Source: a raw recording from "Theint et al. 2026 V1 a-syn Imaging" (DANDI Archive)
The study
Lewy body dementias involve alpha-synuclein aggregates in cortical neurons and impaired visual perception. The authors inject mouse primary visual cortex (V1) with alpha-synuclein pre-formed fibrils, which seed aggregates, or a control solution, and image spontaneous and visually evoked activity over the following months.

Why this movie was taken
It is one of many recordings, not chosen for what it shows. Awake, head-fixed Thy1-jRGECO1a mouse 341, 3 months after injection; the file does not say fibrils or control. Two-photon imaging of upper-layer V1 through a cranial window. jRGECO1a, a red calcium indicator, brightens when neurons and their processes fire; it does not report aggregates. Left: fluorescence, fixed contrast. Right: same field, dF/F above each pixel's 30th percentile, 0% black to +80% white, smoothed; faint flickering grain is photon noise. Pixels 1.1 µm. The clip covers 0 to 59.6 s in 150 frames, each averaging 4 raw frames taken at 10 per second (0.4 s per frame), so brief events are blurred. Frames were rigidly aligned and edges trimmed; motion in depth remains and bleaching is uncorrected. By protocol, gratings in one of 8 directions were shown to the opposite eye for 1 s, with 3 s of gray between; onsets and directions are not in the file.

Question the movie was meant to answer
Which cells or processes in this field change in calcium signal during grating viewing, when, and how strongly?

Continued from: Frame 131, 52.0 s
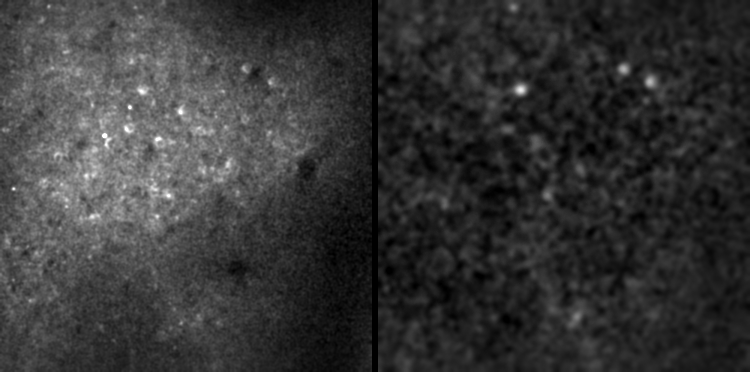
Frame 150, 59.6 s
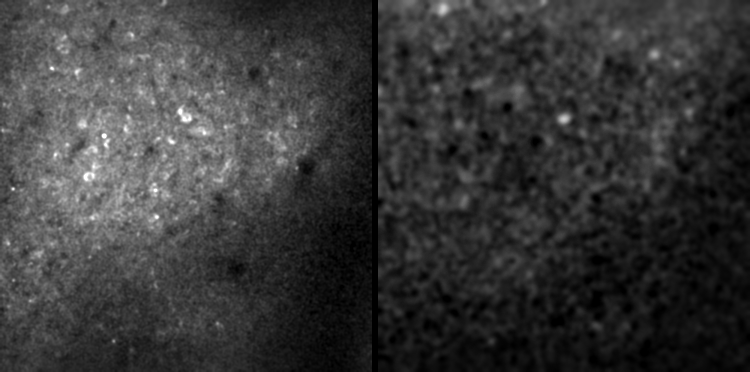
The ring-shaped neuron completes its last two surges in the recording, both weaker than its strongest. After its onset at 52.0 s it reaches about 41% above its local baseline at 52.4 s. It rises again at 56.0 s and reaches about 45% at 56.4 s, each time with the screen light or one frame after it. The second neuron stays raised through 53.2 s, then rises from 56.0 to 56.8 s and fades by 57.2 s. It peaks slightly later than the ring-shaped neuron, which favours separate calcium responses to a shared stimulus over a common optical effect. An upper-left soma also rises with both cycles.

The strongest single response comes from that soma's neighbour, high at 57.2 s and near the display ceiling at 58.0 and 58.4 s over dark neuropil. It looks filled in the raw fluorescence, consistent with repeated spiking, but is lost by 59.6 s.

At 59.2 s two touching cells beside the edge vessel burst briefly. By 59.6 s the soma at the cluster's upper edge, seen at 13.6, 34.0 and 41.2 s, is strongly raised. The ring-shaped neuron is at rest, and its next expected surge falls just after the recording. Nothing here links the activity to alpha-synuclein.

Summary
Layer 2/3 or nearby upper-layer pyramidal neurons probably supply most of the signal. Spikes admit calcium, jRGECO1a brightens, and pumps and buffers clear the calcium; in Thy1-jRGECO1a mice the signal halves in about 0.11 to 0.18 s [PMC6181368]. Over this minute, small changing sets of neurons fired against a mostly quiet background.

One ring-shaped neuron rose on all 15 cycles, 4 s apart, from 0.0 to 56.4 s. Its peaks were 38 to 73% above its local baseline, averaging about 59% over the first eleven cycles and 41% over the last four. A second neuron, an upper-left soma and a structure near the field's edge joined some cycles. Other groups fired between surges, the largest at 5.6 to 6.0 s with fifteen to twenty sites, others at 13.6, 31.2, 34.0 and 41.2 s.

The whole field also brightened on each cycle, by a similar amount in vessels and unlabelled tissue, probably from stray stimulus-screen light. Silent tissue kept its structure apart from slow drift and slight shifts near 31 and 47 s, so abrupt depth motion is not the main cause of the field-wide rises and falls.

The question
The movie answers this largely for one cell and partly for others. The uniform light recurs every 4 s, matching the protocol. It is absent from a black-screen recording of the same field, so it is a probable stimulus marker, though not a recorded onset. The ring-shaped neuron rises in the same 0.4 s frame as this light, is usually highest one frame later and mostly decays within about 1.2 s of its peak. The light could add only about 4% to it. In the black-screen recording the same neuron fires irregularly, with no 4 s rhythm. It is therefore probably grating-driven. The second neuron (clearest at 48.4, 52.0 and 56.8 s), the upper-left soma and the edge structure are weaker candidates. The cells beside vessels fired only occasionally. Strong responses reached or exceeded +80%, where the display saturates. Individual processes cannot be resolved, and neuropil changes are mixed with stray light. Missing directions prevent a test of tuning; unknown treatment prevents any conclusion about alpha-synuclein.

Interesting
1. The ring-shaped neuron responds on every cycle, but more weakly late on. This could reflect broad direction tuning or a response to the luminance change, with adaptation; slow focus drift could mimic the decline. I am confident of the locking to the light, less so of what feature drives it. Recorded directions, randomized intervals and luminance-matched blank trials would test these.

2. Some neurons favour another phase. A soma at the cluster's upper edge burst at 2.4, 13.6, 34.0 and 41.2 s, each 1.2 to 2.4 s after a light pulse, and a sparse-tissue cell at 5.6, 13.6 and 41.2 s, 1.2 to 1.6 s after. Responses to grating offset or delayed inputs are possible. Confidence is moderate to low, because many cycles are skipped. Varying grating duration would separate offset responses from delay.

3. Wider activations at 6.0, 13.6 and 31.2 s raise neuropil where labelling is dense, without added screen light. Arousal or running may cause them; locomotion is known to increase visual responses of mouse V1 pyramidal neurons [PMC5030095]. This is tentative, because small depth shifts could add to them. Pupil, face and running records, plus a calcium-insensitive fluorophore, would test it.

